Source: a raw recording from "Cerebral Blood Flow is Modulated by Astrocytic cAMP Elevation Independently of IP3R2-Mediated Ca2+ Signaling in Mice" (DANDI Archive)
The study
Astrocytes wrap the brain's blood vessels. The authors ask whether raising astrocyte cAMP with a light-driven enzyme, bPAC, changes vessel diameter, and whether this needs calcium release through the IP3 receptor type 2.

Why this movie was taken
It is one of many recordings, from the comparison group for the bPAC mice. An awake male C57BL/6j mouse, 11 weeks old, received a 1 s blue-light pulse at 18.9 to 19.9 s; an even flash then is light leaking into the camera. Somatosensory cortex is viewed from above with a one-photon macroscope. Left: fluorescence of Pink Flamindo in astrocytes, brighter as cAMP rises; vessels are dark. Right: smoothed brightness change from the first 18 s, mid-grey for none, black -12%, white +12%. The clip is an excerpt (raw frames 231-830 of 1600) running 0 to 119.2 s, 150 frames about 0.8 s apart, each averaging four raw frames. Single cells are not resolved; scale is not recorded. Motion and bleaching are uncorrected; these and blood volume also change brightness. The picture may be rotated or mirrored.

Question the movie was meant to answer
Does the cAMP indicator signal change after blue light in a control mouse, and if so when and where?

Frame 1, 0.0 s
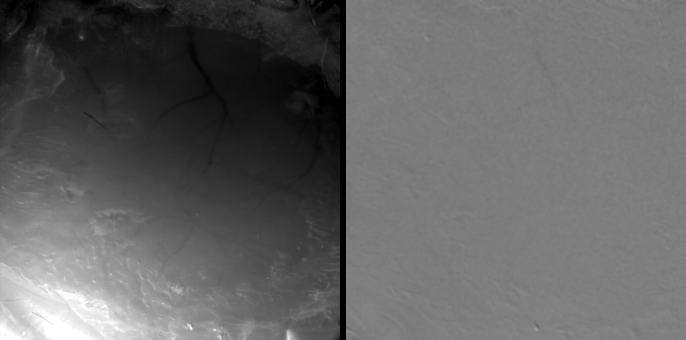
Astrocytes in this awake mouse's somatosensory cortex tile the tissue and press their endfeet against nearly every vessel, so their chemistry is well placed to influence arteriole tone. Their cAMP is made by adenylyl cyclases, classically downstream of Gs-coupled receptors such as those for noradrenaline, and is broken down by phosphodiesterases. Pink Flamindo in the astrocytes brightens as cAMP rises, while haemoglobin absorbs light, so a branching surface vessel and its finer neighbours stand out dark against the pooled glow of many unresolved cells. The steep brightness gradient toward one edge probably reflects uneven illumination and bright tissue or bone around the window, not a cAMP gradient.

The bPAC mice test whether light-driven cAMP synthesis changes vessel diameter. This comparison animal asks what blue light does without that drive, through native signalling, arousal, blood flow or the indicator itself.

For now the cortex is at rest: the change map is almost uniformly mid-grey, so indicator signal sits close to its 18 s average everywhere. A faint dark trace follows the main vessel trunk, which could mean slightly more blood there than average or a tiny shift of the brain; one frame cannot separate them. Resting brightness does not give an absolute cAMP level.

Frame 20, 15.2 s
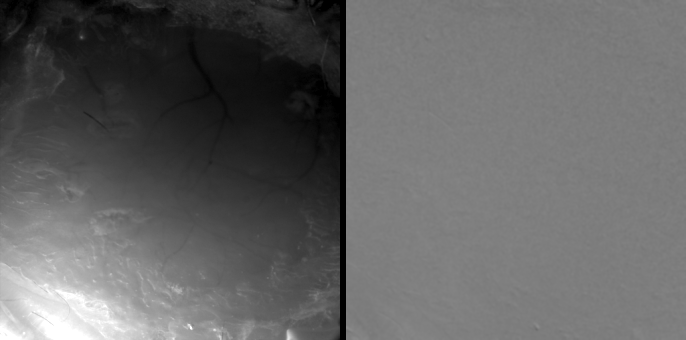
The astrocytes hold a steady resting cAMP signal through the last seconds before the blue light: the change map stays within about a percent of mid-grey over tissue, with no patch that brightens and persists. Production by adenylyl cyclases and breakdown by phosphodiesterases are probably close to balance, though small or local changes could be lost in the pooled glow.

What does vary is small and reversible. The main vessel trunk is slightly lighter than average at 2.4 s and about 1% darker at 8.0 s. In the sharpest resting swing it then jumps to about 1.5% lighter at 8.8 s, with tissue up about 0.7%, before darkening again by 12.8-13.6 s. When tissue dims, the trunk's shadow deepens relative to its flanks, as it would if blood volume rose and more haemoglobin absorbed light. Spontaneous vasomotion near 0.1 Hz is known in awake mouse cortex, but these frames do not establish a rhythm. Faint paired light and dark edges on fixed features show a very slow drift of the field. A response to light must exceed this background.

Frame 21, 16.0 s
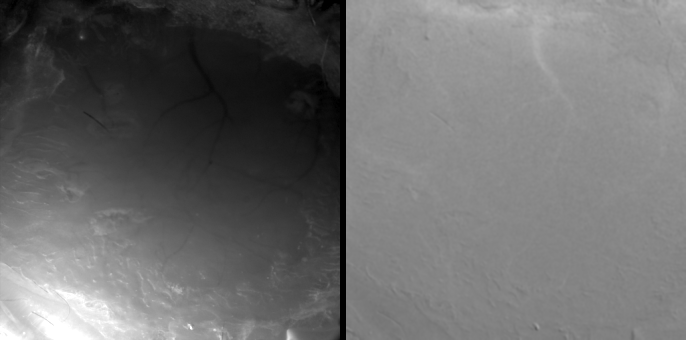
The cortex leaves its quiet baseline about 3 s before the blue light, so this change cannot be a response to the pulse. Within one 0.8 s step, central tissue brightens by roughly 1%, the dim tissue beside the main vessel trunk by about 2-3% and the trunk by about 3-4%, more than in the earlier swings. Paired light and dark edges reappear on fixed surface features with a tiny sideways jog of the field, so the brain or window moved as well, probably because the awake mouse did.

A rise in astrocyte cAMP is a poor explanation: in awake mice it builds over tens of seconds even under strong noradrenergic drive (PMC6981284), and it should not favour the blood-filled trunk. The trunk's shadow becomes shallower, from about 8.4 to 7.5% below its flanks, and slightly narrower. Defocus would broaden it, and the few percent of added light seen here is too little to fill it so far. Brief emptying or narrowing of the vessel fits better for the trunk. The tissue's gain is nearly the same absolute amount in dim and brighter cortex, so a little added light could contribute there. Whether it persists will help separate these.

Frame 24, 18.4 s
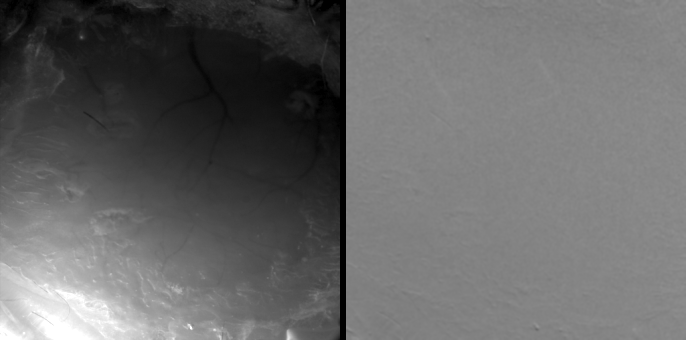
The cortex has come back close to baseline before the pulse, so the earlier brightening was a transient of roughly two seconds and not the start of a sustained cAMP rise. It peaked at 16.8 s, with tissue about 2% and the trunk about 4% above rest, when the main trunk, its side branch and a second vessel further across the cortex all lightened. By 17.6 s the tissue was near its resting average while the trunk and side branch stayed slightly light, and only a trace of the trunk remains now.

Because the change follows several vessels and briefly outlasts the tissue brightening, a short fall in their blood content, letting more fluorescence through, is the most plausible reading for the vessels. The trunk's shadow lost about a fifth of its strength at 16.8 s without broadening, which neither defocus nor so small an added glow would do. Movement of the mouse probably accompanied it and could have shifted pressure or vessel tone; these cannot be separated here. Astrocyte cAMP would usually decline more slowly. No flash is visible yet, but the mouse may enter the pulse having just moved.

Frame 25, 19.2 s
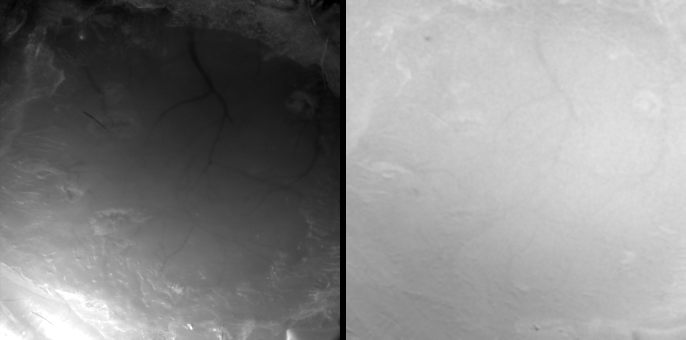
The blue pulse is now on, and the cortex brightens within one 0.8 s step by about 8% over the central tissue and less toward the brightest edge. This is best read as blue light reaching the camera, not astrocytes making cAMP: it is too abrupt and broad, and surface features and tissue around the window brighten too. These cells should lack bPAC, so light has no engineered route to cAMP.

The main trunk, its branch and a vessel further across gain less than the tissue around them. Haemoglobin absorbs blue strongly, so light returning through tissue, or autofluorescence it excites, would carry such vessel shadows. Dilation could also darken vessels, but cannot be separated during the flash. Mapple-based indicators can also be photoactivated by blue light, so a brief afterglow would not prove cAMP rose.

The transient near 16 s lightened vessels instead, which weakens blue stray light as its cause.

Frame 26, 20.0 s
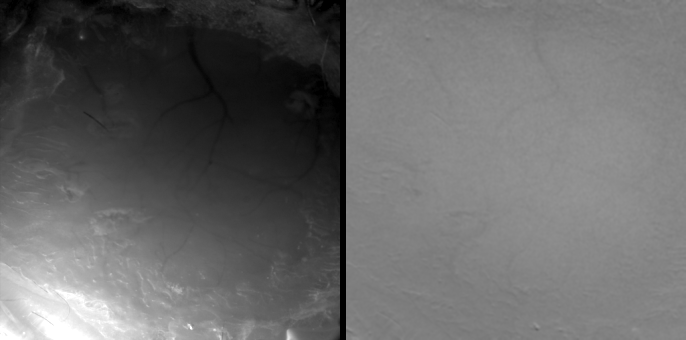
The brightening ends with the blue pulse: the astrocyte signal over central tissue falls from about +8% to roughly +1% in one 0.8 s step. Such a fast, field-wide collapse supports leaked light, because cAMP is usually cleared by phosphodiesterases over seconds or longer. The small remainder is no larger than the pre-pulse swings. It is probably a trace of the flash within this frame's averaging; brief photoactivation of the indicator or ordinary fluctuation is also possible, so it does not show that cAMP rose.

The upper main trunk, its side branch and a vessel further across stay slightly darker than their surroundings although most of the flash has gone. The trunk's shadow is about as deep as during the flash, but only slightly deeper than at rest and within its resting scatter, and it is no wider. Vessels that were light before the pulse have simply regained normal contrast, so dilation is not shown. Blue light alone does dilate cortical arterioles in mice without opsins (PMC5290324), so growth of these shadows over the next seconds would be the test. Dark edges on fixed surface features show that slight drift also contributes.

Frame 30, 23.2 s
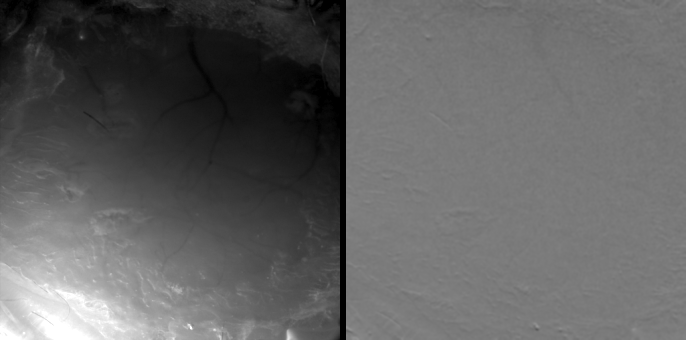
The astrocytes show no detectable cAMP rise in the first three seconds after the blue pulse. The small excess left at 20.0 s is gone by 20.8 s, and the tissue then stays at or slightly below its resting average through 23.2 s, with no patch that brightens and holds. That fits residual flash averaged into the 20.0 s frame better than a cAMP signal. A slower response remains possible, because cAMP can build over many seconds, and a slight rise in blood volume could mask a small one.

The vessels do not show sustained dilation either. The shadows on the trunk, side branch and farther vessel almost vanish by 20.8-21.6 s, so most of the earlier darkening probably belonged to the flash. A thin dark line returns at 22.4 and 23.2 s, but it hugs one margin of the trunk, while fixed surface features show paired light and dark edges. A slight brain shift explains this more simply than widening, although a small one-sided widening cannot be excluded.

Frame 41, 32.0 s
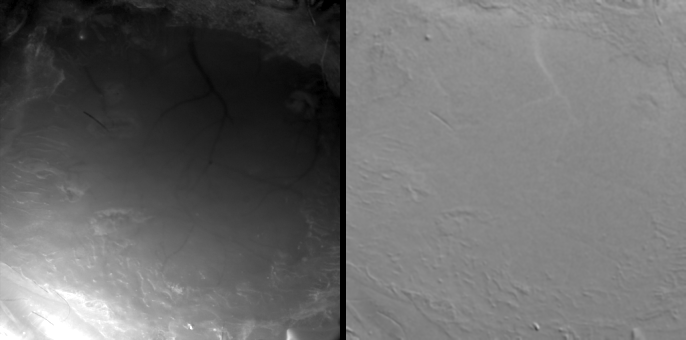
The cortex is back to brief, reversible swings like the one before the pulse, with no sustained astrocyte cAMP rise up to about 12 s after it. The main trunk with its side branch lightens at 25.6-26.4 s along with the tissue, mostly fades by 27.2 s, turns about 1% darker than average from 28.0 to 31.2 s, then lightens again at 32.0 s. The first lift is small, about 0.6% over tissue and 1.4% on the trunk, a third of the 16-17 s transient. The second already has the trunk about 2.3% up, so neither needs blue light to explain it.

The reversal in the same vessels fits blood content falling and rising, perhaps with vasomotion or small movements of the mouse: the trunk's shadow weakens by about 8% in the first lift and 12% in the second, without broadening. Each begins with a tiny sideways jog of the field, and stronger paired edges at 32.0 s show this renewed displacement. A small added glow may contribute to the tissue's gain but is too weak to thin the vessel shadow this much. Pink Flamindo reporting cAMP is less likely: the first rise reverses too quickly, though whether the 32.0 s rise lasts is still open.

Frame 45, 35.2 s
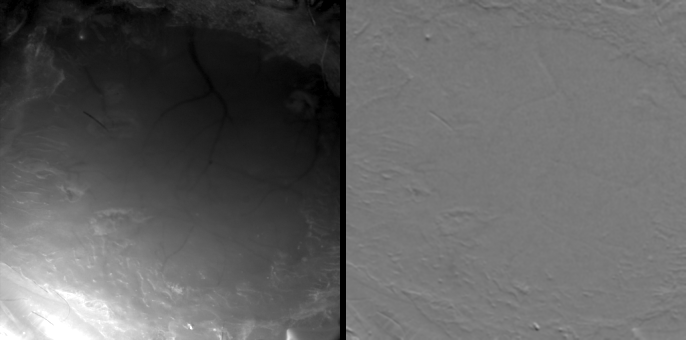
The 32.0 s rise did not last, so it gives no evidence of a delayed astrocyte cAMP response. It peaked at 32.8 s, with tissue about 2% above rest, the trunk near 5% and the side branch and a vessel further across about 3%. By 34.4 s the tissue was back slightly below rest, where it remains at 35.2 s. cAMP build-up and clearance would not normally turn over this fast or favour vessels.

At the peak the trunk lightened across its full width, so a simple sideways shift is not enough, and its shadow lost about a fifth of its strength while becoming, if anything, narrower. A brief fall in blood content, perhaps from constriction or a pressure change as the mouse moved, fits well; defocus would have broadened the shadow. The tissue gained nearly the same absolute amount in dim and brighter cortex, so the larger percentage in the dimmest part need not mean more blood loss there, and a little added light remains possible for the tissue. The thin trunk line left at 34.4-35.2 s is mostly slow drift with a little vessel recovery. Similar transients near 16.8, 26.4 and 32.8 s are unevenly spaced, suggesting irregular bouts more than a fixed vasomotor rhythm.

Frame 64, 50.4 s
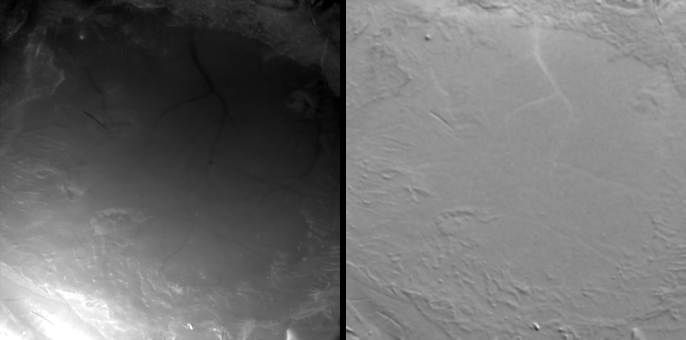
The cortex drifts through small swings, with tissue between about 0.2 and 1.3% below rest until 44.8 s, then makes a larger two-way swing, more likely from blood content and movement than from delayed astrocyte cAMP. By 48.0 s, the tissue is about 1.5% below its resting average and the main trunk about 2.5% below, its shadow slightly deeper, as extra haemoglobin would make it. By 50.4 s all have reversed: tissue is roughly 1.7% above rest and the trunk about 4%. The peak is slightly lower than at 32.8 s, but the climb from trough to peak, over 6% on the trunk, is at least as large.

The sequence fits vessels filling and then emptying or constricting: the trunk's shadow goes from about 4% stronger than at rest to 17% weaker, and narrows slightly. In other awake mice, locomotion dilates pial arterioles within about a second (PMC7556878), which would darken them, so movement acting through pressure, or constriction, is likelier here. Noradrenaline can raise astrocyte cAMP, but that needs sustained release and takes 30-40 s to peak (PMC6981284), so it would not rise and favour vessels within 2 s. A little added light may contribute to the tissue's gain. Whether the tissue stays bright after the vessels recover is the useful test.

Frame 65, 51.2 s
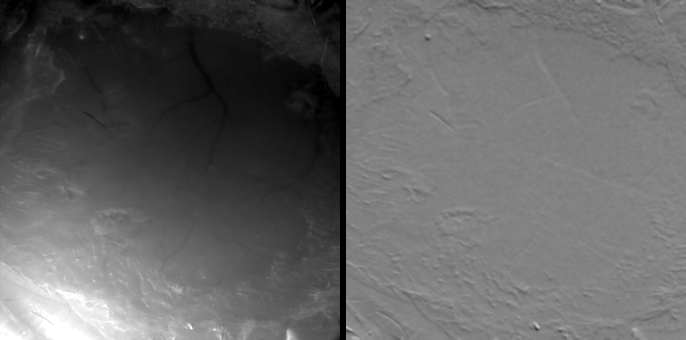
The astrocytes fail the test for a delayed cAMP rise: within one 0.8 s step the tissue falls from about 1.7% above rest to its resting average, while the vessels are the part that stays light. A second messenger cleared by phosphodiesterases would more likely have left the tissue bright for seconds.

The main trunk has lost most of its lightening, and its upper end all of it, yet a thin light line persists along the trunk, the side branch and a vessel further across. The extra gain in the dim cortex around the trunk has gone too, so a small added glow does not easily explain what remains. Part of the line is the slow drift of the brain under the window, which also keeps the paired edges on fixed surface features. Even with that drift allowed for, the trunk's shadow is still about 9% weaker than at rest, so the vessel is probably also slightly short of blood, relaxing from a brief constriction or refilling after a pressure change, as after the 16-17 s transient.

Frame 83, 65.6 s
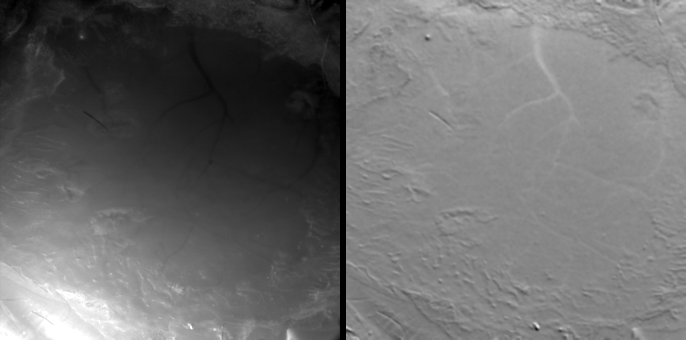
The cortical vessels lose their dark contrast again, probably because they hold less blood. From 53.6 to 60.8 s the tissue wanders between its resting average and about 1.3% below. The main trunk lightens by 63.2 s. By 65.6 s the side branch, the farther vessel and fine distal branches have joined it, with central tissue about 1.3% above rest, the dim tissue beside the trunk about 2.5% and the trunk about 4%.

A tiny sideways jog marks the onset near 62.4 s, so the mouse probably moved, but the trunk's shadow is about a quarter weaker and slightly narrower even when displacement is allowed for. Defocus would broaden it, and the small added glow possible here could not thin it so far. Constriction or a pressure drop would fit, perhaps with arousal, though no behaviour is visible here.

The rise builds in steps over about 3 s, with a partial dip at 64.8 s. That is still quick for astrocyte cAMP, and its vessel pattern and 45 s delay do not point to a blue-light response.

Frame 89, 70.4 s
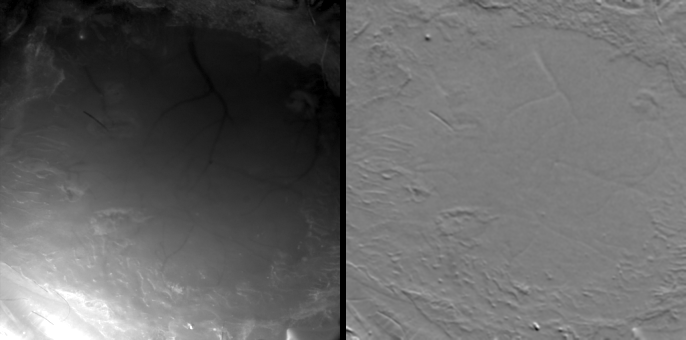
The cortical vessels stay light for several seconds and then regain their dark contrast, ending the longest of these episodes without leaving a raised astrocyte cAMP signal. The tissue falls back to about 0.6% above rest at 66.4 s while the main trunk remains light across its full width. Both then brighten again to a second peak at 67.2-68.0 s, with tissue roughly 1.5-2% above rest and the trunk about 5%. By 70.4 s the tissue is at or slightly below rest.

A dip and rebound within 0.8 s steps is too quick for ordinary cAMP clearance and synthesis. Overlapping falls in blood content, perhaps from constriction or pressure changes as the mouse moved, fit better: the trunk's shadow stays about 20-25% weaker than at rest from 65.6 to 68.8 s and does not broaden, and the field makes its largest sideways jog so far between 67.2 and 68.0 s. That jog also explains why fine distal vessels stand out briefly at 67.2 s. The dim cortex and tissue beyond the window edge near the trunk gain most, so a little added light there remains possible, but the vessels' own change needs less blood. The thin lines remaining on trunk and side branch accompany persistent paired edges, again suggesting drift.

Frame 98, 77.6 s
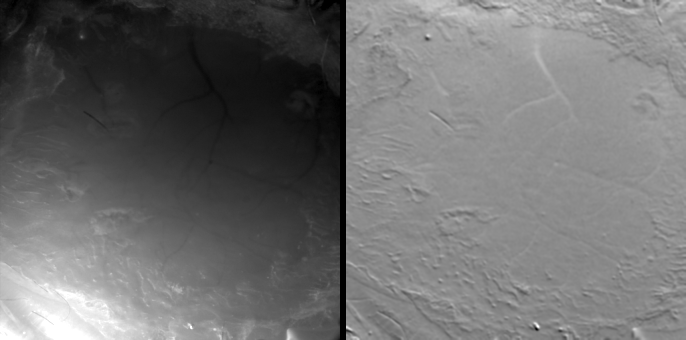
The astrocytes show no sustained cAMP rise through 76.0 s, with tissue within about 0.4% of rest. The cortex then brightens, nearly a minute after the pulse: a small lift at 76.8 s is followed within one 0.8 s step by tissue reaching roughly 1.7% above rest, the dim tissue beside the trunk about 3% and the main trunk about 4%. That onset is too sudden and too vessel-weighted to suggest new cAMP synthesis.

Fine distal vessels appear lighter at 76.8 s, while the upper trunk's line weakens. The field jogs sideways in this step, and the trunk's shadow keeps its resting strength once that is allowed for, so this first sign is mainly displacement, probably the mouse moving.

At 77.6 s the vessels themselves change: the trunk's shadow is about 18% weaker and slightly narrower, as a fall in blood content or constriction would make it, where defocus would broaden it. The gain is also strong around the trunk's dim upper end and continues beyond the window edge, which blood loss from cortical vessels alone does not explain, so a little added light probably accompanies it.

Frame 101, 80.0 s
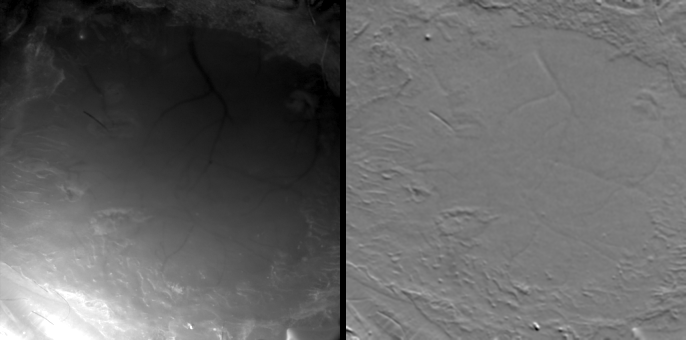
The cortical vessels regain their dark contrast within about 2.5 s, and the astrocytes keep no raised cAMP signal. Tissue and main trunk stay bright through 78.4 s. Tissue then falls most of the way to rest by 79.2 s, and by 80.0 s it sits about 0.5% below. cAMP clearance by phosphodiesterases would not usually be so complete so quickly, and one minute after the pulse nothing ties this episode to blue light.

The trunk is as light at 78.4 s as at 77.6 s, and its shadow is as weak, although the glow around its upper end has eased slightly. At 79.2 s, with tissue nearly back, the shadow is still about 10% weaker than at rest. Added glow alone explains that lag poorly; vessels refilling after a brief loss of blood would fit, probably with movement. At 80.0 s the shadow has its normal depth and width, and the light margin beside a dark one on the trunk is the mark of slow displacement.

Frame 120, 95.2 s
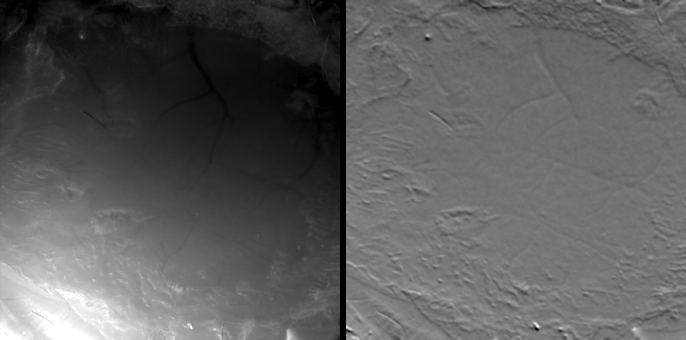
The astrocytes still show no delayed cAMP rise 60-75 s after the blue pulse; if anything, the pooled signal drifts down. Tissue goes from about 0.5% below rest at 80.0 s, through a return to rest at 83.2 s, to roughly 1.5% below at 90.4-95.2 s, a little lower beside the trunk, and no patch brightens against this trend.

Uncorrected bleaching may contribute, but it should be smooth and should not reverse. Here the tissue recovers partly at 88.0-88.8 s and then loses about 1% in a single 0.8 s step at 89.6 s, as the trunk's shadow deepens slightly. Slightly fuller vessels would produce that, so blood volume explains at least this step. The shadow is back near its resting depth by 92.8-95.2 s while the tissue stays dim, so vessel filling does not account for the whole decline. Lower astrocyte cAMP is possible, but this single signal cannot isolate it, and bleaching could also hide a small, slow rise.

The light margin beside the dark one on the trunk persists throughout, pointing to slow, lasting displacement and not to dilation or constriction.

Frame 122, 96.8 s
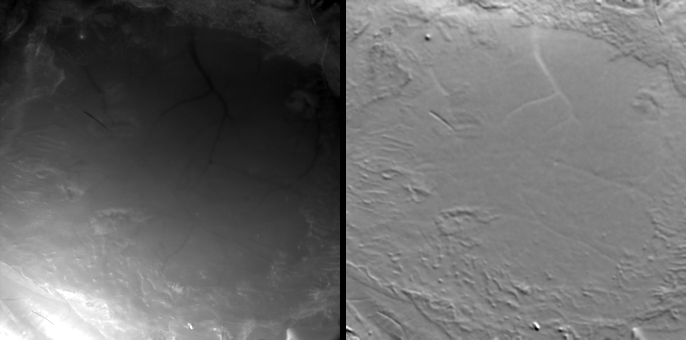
The cortical vessels enter another of the recurrent episodes in which they lose dark contrast, about 77 s after the blue pulse, so a delayed astrocyte cAMP response remains an unlikely explanation. The main trunk leads: by 96.0 s it has risen from about 2% below rest to 1% above, while tissue has gained about 1% and is still just below rest. By 96.8 s the tissue has climbed to about 0.5% above rest, and the trunk stands 3-4% above.

A tiny sideways jog accompanies the onset, so the mouse probably moved, but with displacement allowed for the trunk's shadow is still about 19% weaker by 96.8 s and no broader. Vessels losing blood, through constriction or a pressure change, would fit; defocus would not. The gain is greatest around the trunk's dim upper end and beyond the window edge, so some added light probably contributes there.

The tissue's rise, about 2%, is similar to earlier episodes but starts lower, which fits a slow decline, perhaps bleaching, beneath the swings.

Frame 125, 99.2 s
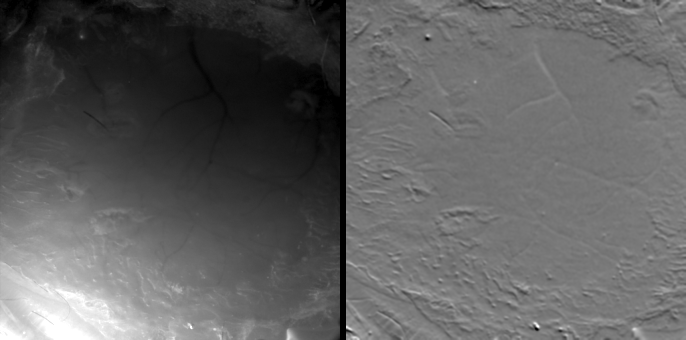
The cortical vessels partly regain their dark contrast and the tissue settles to about 1% below rest, so this episode leaves no raised astrocyte cAMP signal about 79 s after the pulse. The decline takes roughly 1.6 s from 97.6 s, quicker than phosphodiesterases would usually clear cAMP. It stops about half a percent above the level before the episode, and the trunk's shadow is still about 10% weaker than at rest, so the vessels are probably not yet fully refilled.

The order of events favours blood content. At 97.6 s the excess around the trunk's dim upper end has already eased, yet the trunk's shadow is at its weakest, about 22% below rest, its lower part and the side branch are at their lightest, and a curved vessel near the window margin lightens too. Added glow alone would not peak later in the vessels; a brief loss of blood followed by refilling would, as at 78.4 s. The shadow never broadens, so defocus is unlikely. The thin light lines left on trunk and side branch therefore combine slow drift, shown by unchanged paired edges, with incomplete refilling.

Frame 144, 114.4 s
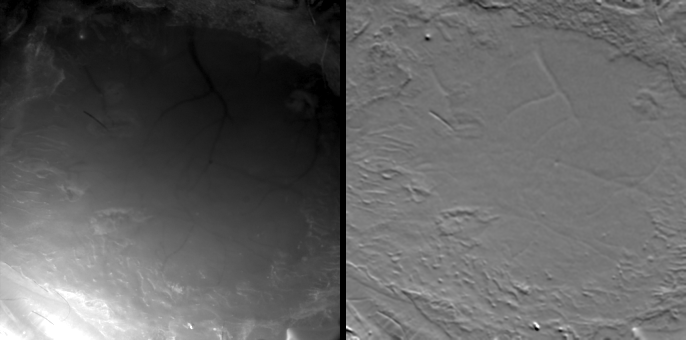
The cortical vessels go through a cluster of brief losses of dark contrast, and the astrocytes come out of it with no raised cAMP signal, now about 95 s after the blue pulse. At 100.8-101.6 and 107.2 s the tissue lifts to about rest and the main trunk to about 2% above, with a smaller lift at 104.8 s between them. Tissue is about 1.2% below rest at 104.0 s, 0.8% below at 109.6 s and again about 1.2% below from 112.0 to 114.4 s. A cAMP rise driven by receptors would not usually clear and rebuild on this schedule.

The trunk's shadow weakens by up to about 19% and refills only partly between lifts, so the vessels seem to hold slightly less blood through much of this stretch. The lifts again extend around the trunk's dim upper end and past the window edge, so some added light may accompany them. With the 97 s episode, they come roughly 2-5 s apart, closer than before. That could be a cluster of small movements or a vascular oscillation, but so few uneven events cannot establish a rhythm.

The troughs do not clearly deepen, so any bleaching is slow here. The light and dark margins on the trunk persist, again indicating slow displacement.

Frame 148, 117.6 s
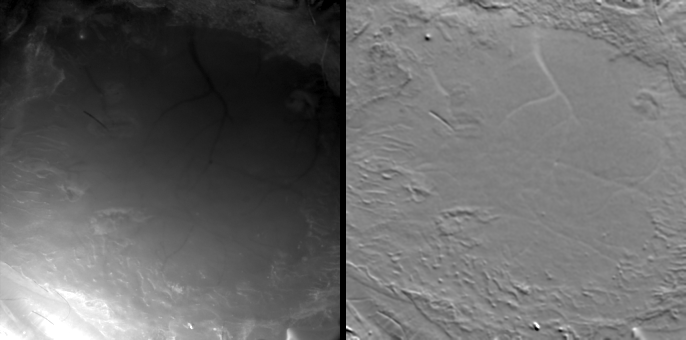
The cortical vessels begin another episode of lost dark contrast about 96 s after the blue pulse. It starts abruptly: tissue climbs from about 1.2% below rest at 115.2 s to 0.3% below by 116.0 s, then creeps to just above rest. The main trunk rises about 2% in that first step and reaches about 2.3% above rest by 117.6 s, its dark margin fills in, and the side branch and curved vessel near the window margin become slightly lighter.

Vessels continuing to lighten as tissue levels off fits falling blood content better than astrocyte cAMP synthesis, and the trunk's shadow weakens progressively to about 17% below its resting strength without broadening. A tiny sideways jog marks the onset, probably movement of the mouse, and brightening around the trunk's dim upper end again leaves room for some added light.

The roughly 10 s gap since 107.2 s argues against a regular oscillation. Whether this rise reverses is still open, but so far this control cortex shows no sustained cAMP response attributable to blue light; a small or slow one could be hidden by blood volume and bleaching.

